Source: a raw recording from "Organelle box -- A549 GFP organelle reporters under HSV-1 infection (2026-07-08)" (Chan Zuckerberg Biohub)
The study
Live A549 human lung adenocarcinoma cells, each well carrying one GFP-tagged organelle marker, were left uninfected or infected with mCherry-tagged herpes simplex virus 1 at MOI 3 and imaged on a spinning-disk confocal every 3 h.

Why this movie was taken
It is one field of an uninfected control well (A2), one of 18 control fields with this marker, for comparison with 32 infected fields. Nobody chose it for what it shows. Four panels show one field: top left, GFP-TOMM20 (mitochondrial outer membrane), a maximum projection that may not span the cells' whole depth; top right, label-free phase, one plane; bottom left, the virus's mCherry channel, one plane (no virus was added here); bottom right, Hoechst (DNA), one plane. Seven frames, at 0, 3, 6, 9, 12, 15 and 18 h after virus was added to the infected wells; 0.351 µm per pixel. Cells can move, divide or detach unseen between frames. Fluorescence is shown with gamma 0.7 and fixed contrast; the brightest parts can saturate. Bleaching, drift and focus are not corrected. Fields of one well may overlap and are not independent replicates.

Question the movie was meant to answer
Without virus, what do the mitochondrial marker, the cells and their nuclei look like over 18 h, as a baseline for the infected wells?

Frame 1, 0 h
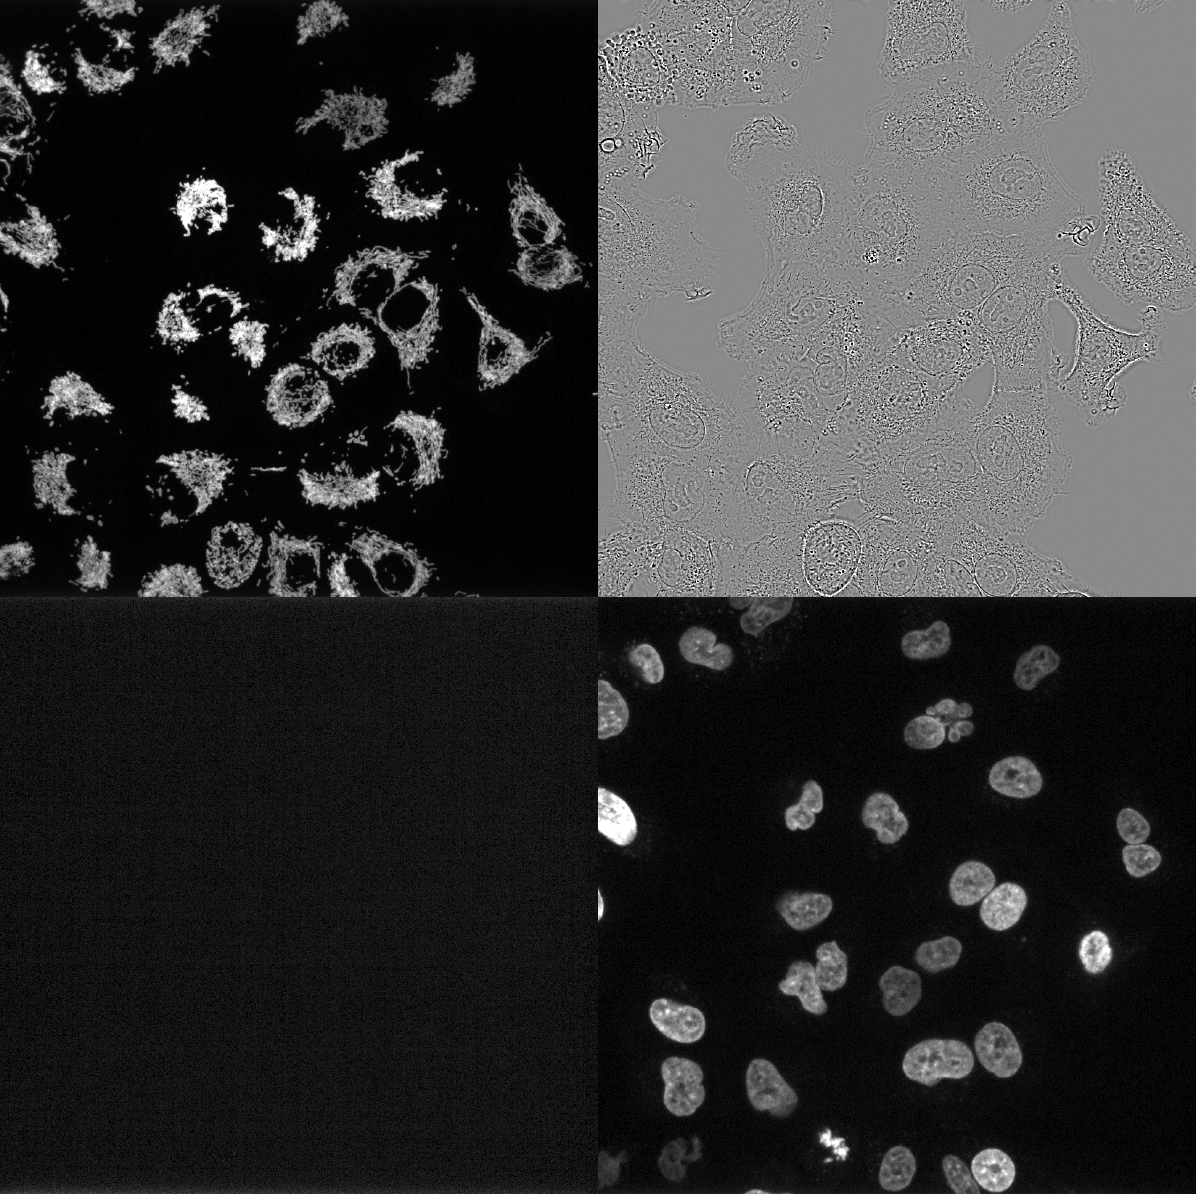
These A549 lung carcinoma cells are in ordinary interphase growth, spread as a loose, incomplete sheet, with mitochondria gathered near each nucleus. TOMM20 is a receptor of the outer-membrane import complex, so its GFP tag outlines mitochondria whatever their membrane potential; it reports shape and position, not respiration. Mitochondria normally fuse, divide and travel along microtubules, and here they range from long threads in some cells to dense, short-element crescents on one side of the nucleus in others. That variety exists without virus, as does the cell-to-cell difference in TOMM20 signal, which probably reflects uneven expression of the tag.

One cell near the lower edge is in mitosis: its DNA is condensed into an irregular chromosome cluster, probably prometaphase, the cell has rounded up, and its mitochondria are short pieces scattered through the cytoplasm. In other cells, Drp1-driven fission at mitotic entry helps share mitochondria between daughters. Most nuclei are smooth ovals with dark areas that are probably nucleoli, but some are lobed and one is accompanied by a cluster of small nuclear bodies, perhaps from an earlier faulty division.

The mCherry channel shows no cell-shaped signal, as expected without virus. The series now tests how much mitochondria, nuclei and cell density change over 18 h through growth and culture alone.

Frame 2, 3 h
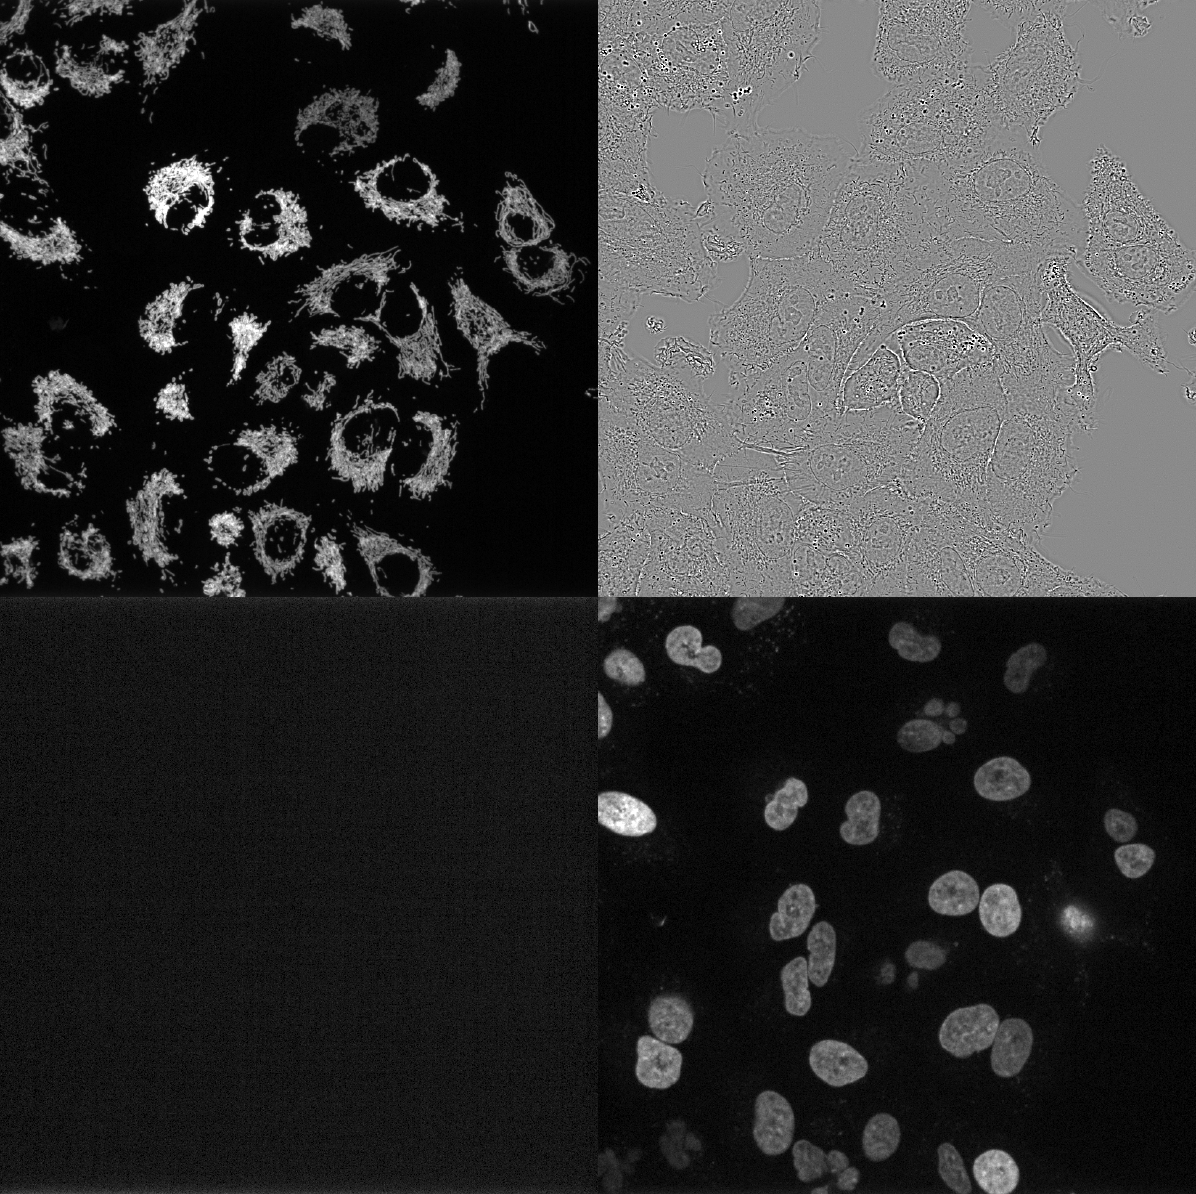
The culture keeps growing, and its mitochondria are being rearranged without virus. The mitotic cell has left mitosis: its condensed chromosomes are gone, and a group of lobed and small nuclear bodies with two compact mitochondrial clumps lies near its former place. One clump, a ring about 11 µm across, has no nucleus in the imaged plane, while the nuclear bodies crowd around the other. They are probably the cell's products, which would point to uneven chromosome segregation, though the division itself fell between frames. Slightly above centre of the lower sheet, a flat cell with a ring of mitochondria has been replaced by two small, phase-bright-edged, still-rounded neighbours with small, dim nuclei. This suggests a second recent division; in cells this round, much of each nucleus probably lies out of plane.

Interphase cells have shifted and reshaped their networks. Two crescents in the upper sheet now nearly encircle their nuclei, while the spindly cell at the right sends mitochondria into its processes, probably along microtubules. Perinuclear layout therefore changes within 3 h at baseline, so a single crescent or ring would be weak evidence of infection.

The cell with clustered small nuclear bodies persists, so that abnormality is at least tolerated over this interval. The mCherry channel still shows no cell-shaped signal.

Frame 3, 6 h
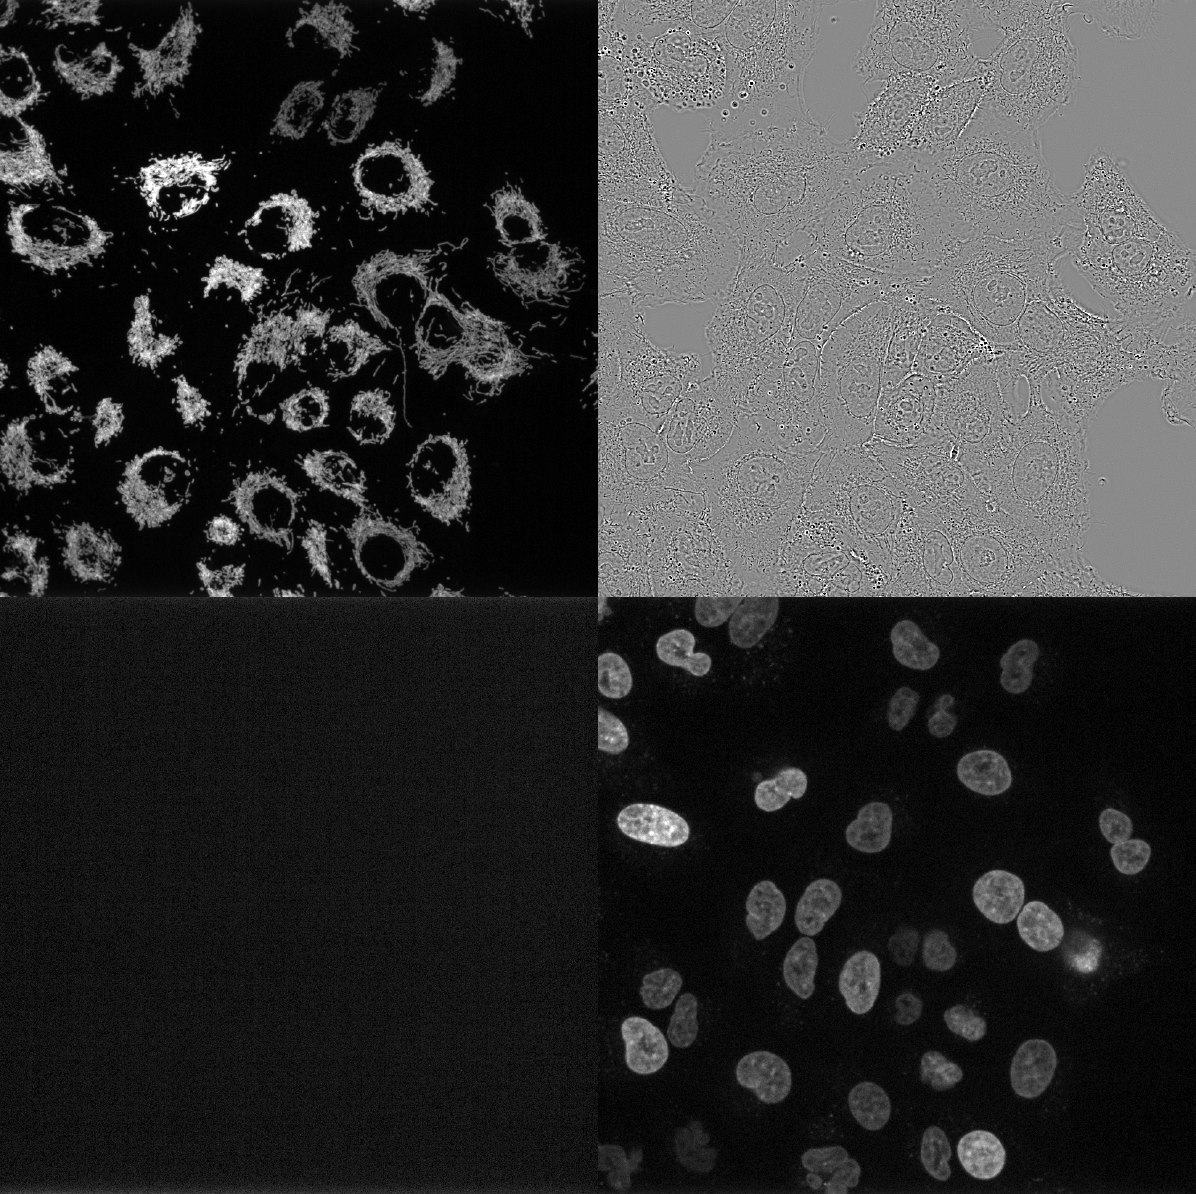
Division is driving most of the change. The cell with clustered small nuclear bodies has probably divided: two small neighbours with the same dim TOMM20 signal occupy its place, one nucleus oval, the other with a bud. So that abnormality did not block division; its small bodies may have rejoined the main chromosomes at mitosis, with the bud perhaps marking a segregation error. Two other large cells, one in the lower sheet and one near its left edge, also seem to have been replaced by pairs of small cells. Each pair shares out the mitochondria, already networked around or beside the small, probably early-G1 nuclei. All three mitoses fell between frames.

The lobed nuclei near the lower edge persist, with compact mitochondria. The spindly cell has flattened against its neighbours, so their filamentous networks now overlap in projection. Long threads coexist with short elements and no general fragmentation appears. The mCherry channel remains free of cell-shaped signal.

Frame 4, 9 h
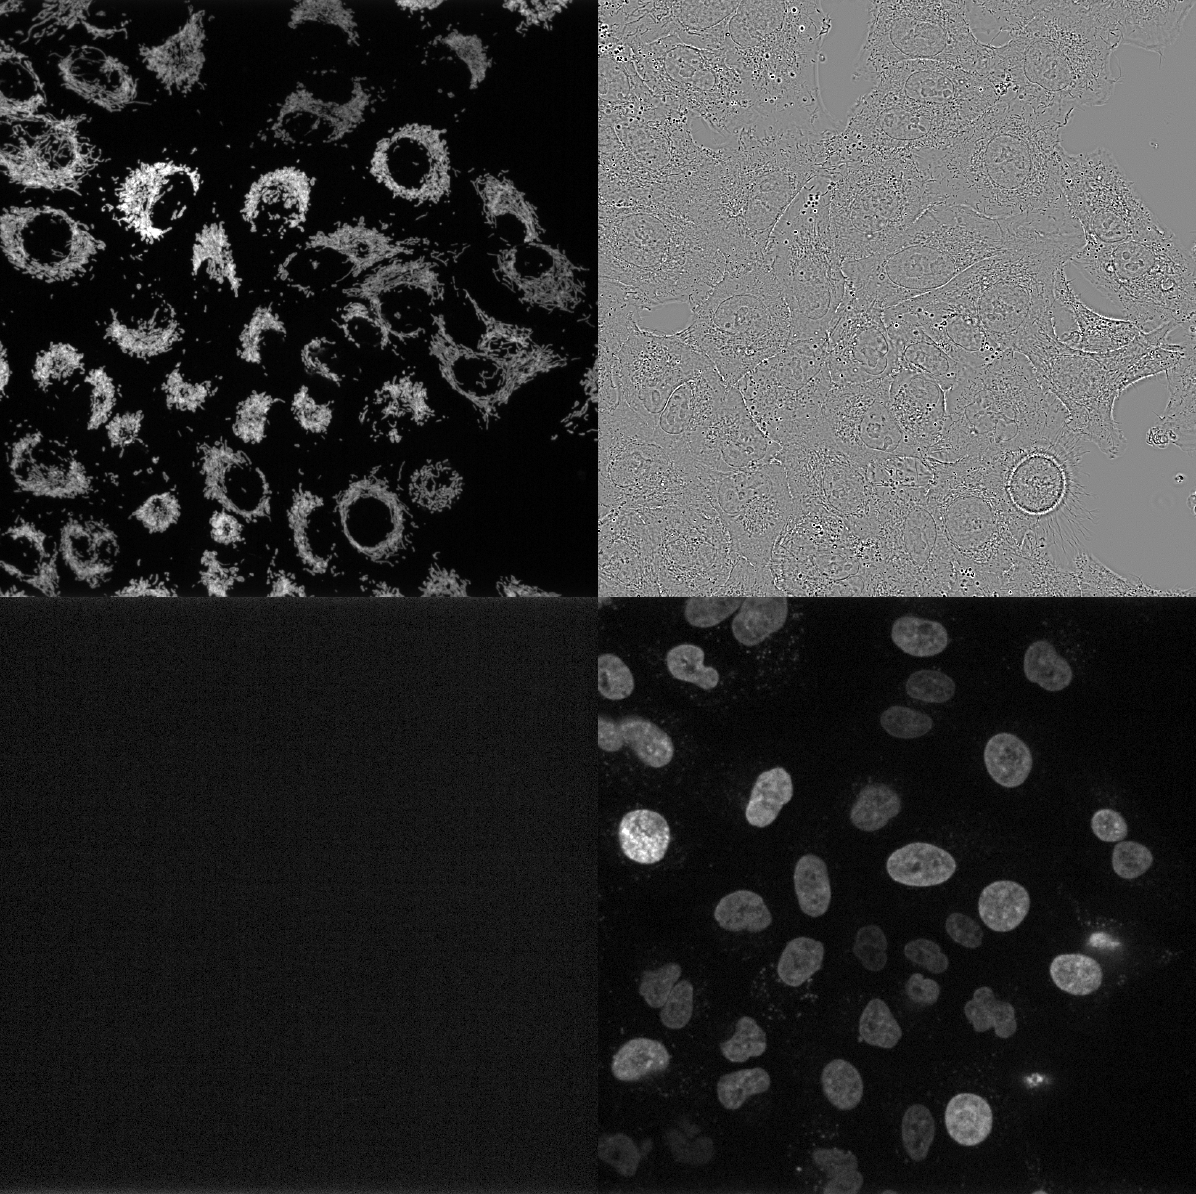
Division continues, and this time the field catches a cell in the act. At the lower free edge, a cell that had an oval nucleus and a mitochondrial ring has rounded up for mitosis, leaving radiating retraction fibres that probably keep it attached to the substrate. Its mitochondria are now short, separate pieces spread through a compact disc, consistent with mitotic fission. Its DNA is condensed, but the single plane shows only a small bright part, so the stage is unclear.

Another large cell in the lower left has probably divided unseen, leaving two nuclei flanked by small mitochondrial clusters. The dim pair seen at 6 h has spread, and both nuclei are now smooth ovals, so the bud did not last.

Interphase cells also travel. A large, bright oval nucleus has vanished from mid-sheet, and one of similar size and DNA signal now lies about 46 µm away, toward the side where that cell's mitochondria had fanned out. It is probably the same cell moving at roughly 15 µm/h, so position alone is weak evidence of identity across 3 h.

Spreading cells are narrowing gaps in the left sheet. Interphase neighbours keep threaded or crescent networks, so fragmentation here belongs to mitosis. No cell-shaped mCherry signal appears.

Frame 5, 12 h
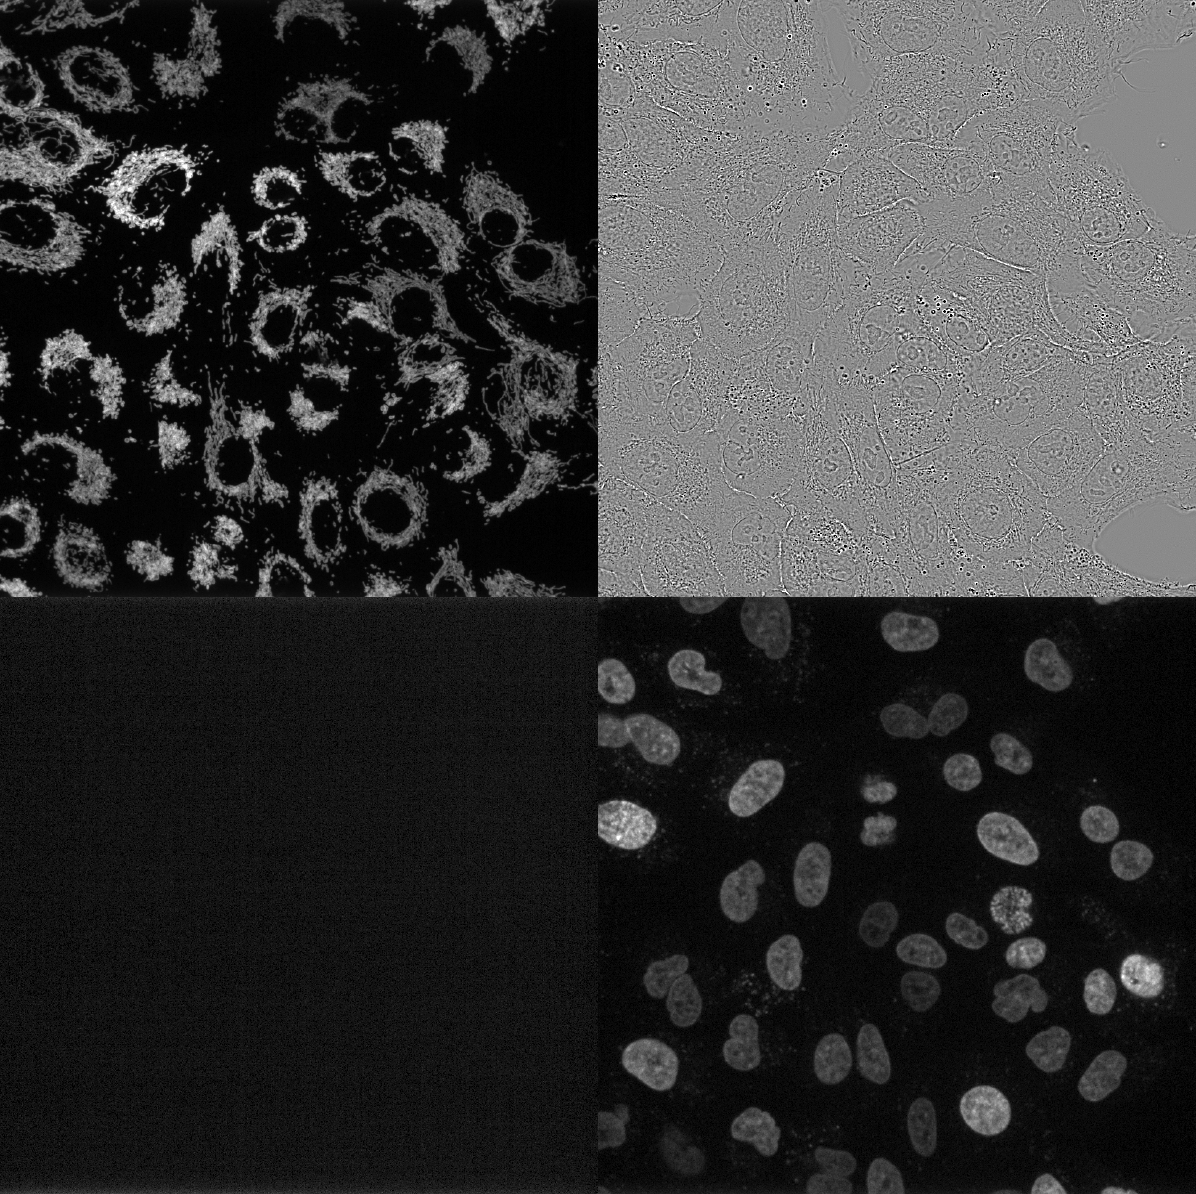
The culture is still proliferating, and neighbouring cells now show several stages of division. The cell rounded at 9 h has probably finished mitosis: two flat cells with separate oval nuclei occupy its place, one with a mitochondrial crescent, the other with an elongated network along one side. Further in, two cells with small, irregular, facing nuclei have replaced one bright-TOMM20 cell. They are probably just past telophase, with chromatin still decondensing, yet each already has mitochondria around its nucleus. A nearby large ring cell has also given way to a pair with smoother nuclei, suggesting a slightly earlier division. Toward the right edge, a large bright nucleus of about 230 µm² has probably also divided: two smooth nuclei of about 125 and 150 µm², with a similar combined DNA signal, lie either side of its former place.

In the right half of the sheet, a previously smooth, round nucleus now contains coarse condensed chromatin within an intact-looking outline, probably prophase. Its mitochondria remain filamentous, so chromosome condensation here seems to precede mitochondrial fragmentation.

Spreading and new cells are filling the lower free edge. The lobed nuclei persist, and mCherry shows no cell-shaped signal.

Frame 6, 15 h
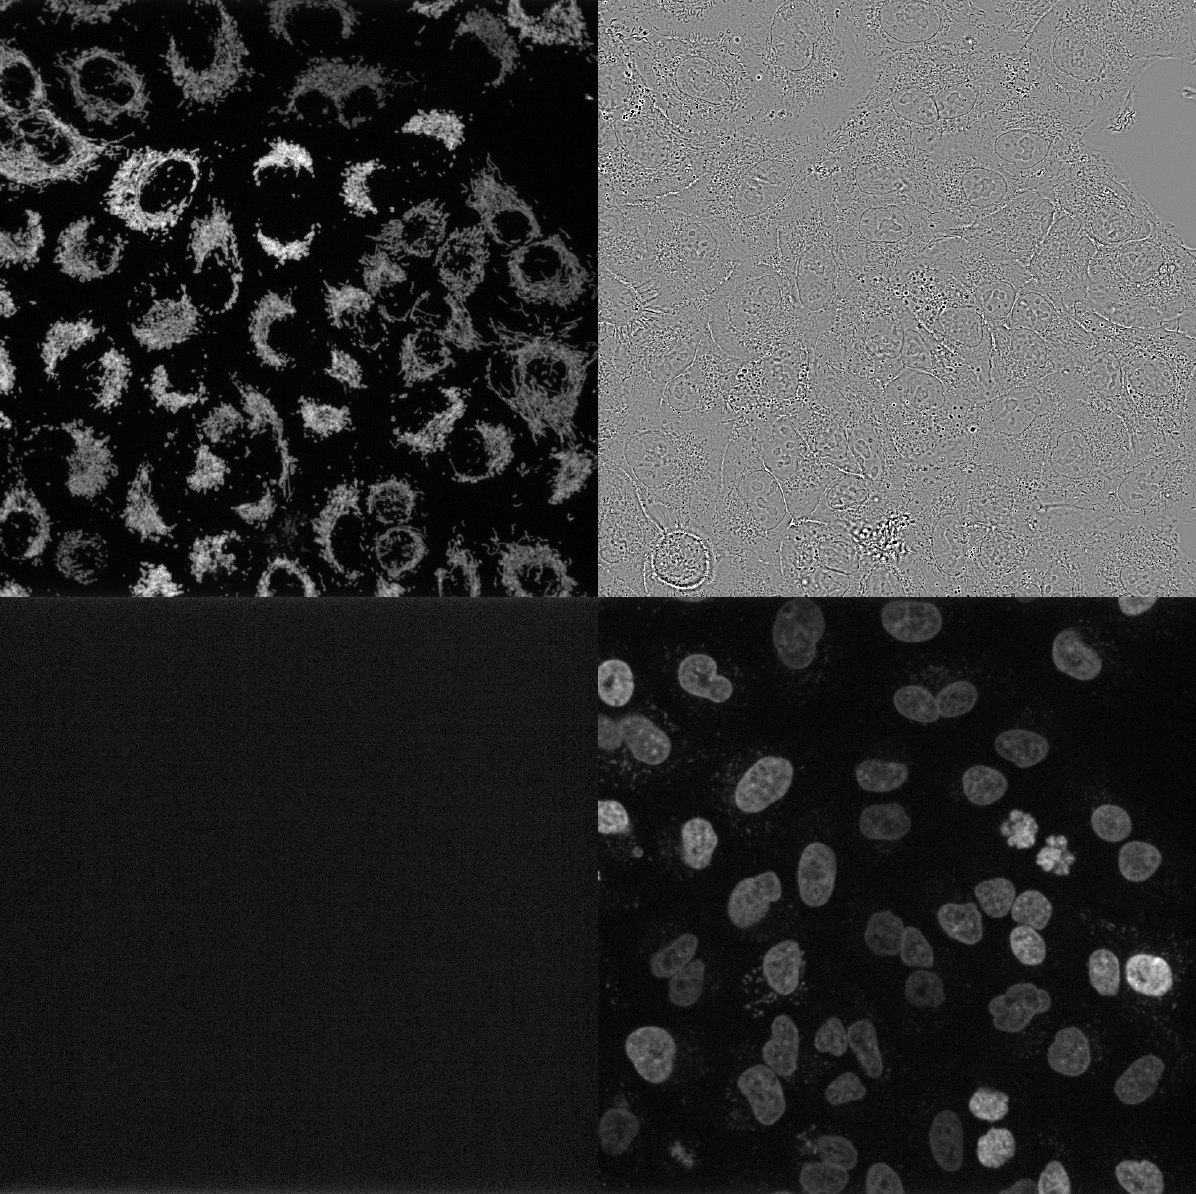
Proliferation continues and is closing the sheet. The probable prophase nucleus of 12 h has been replaced by two smooth, round nuclei, which supports that reading. Beside it, a large cell with an oval nucleus has become two cells with rosette-like, still-condensed chromatin, probably late telophase; the two rosettes carry about equal DNA signal and together match the former nucleus. Threads and short rods of mitochondria already surround each rosette, so mitochondria can be elongated before chromatin fully relaxes, as described for telophase in other cells (PMC8595210). Three more cells have probably divided: one at the left edge and two ringed ones in the lower sheet, one of which left two small nuclei with a cell border between them.

The small facing nuclei of 12 h are now smooth ovals, and their mitochondria have moved from rings to caps on the outer sides, probably as microtubules reorganised after division.

At lower left, a cell with a lobed nucleus has rounded up in mitosis, with an irregular mass of condensed DNA and sparse mitochondrial pieces, so a lobed nucleus need not prevent mitotic entry. Nearby, a granular cluster with only hazy TOMM20 and no clear nucleus may be a dying cell or fragments above the sheet. Cells now cover the lower free edge. mCherry shows no cell-shaped signal.

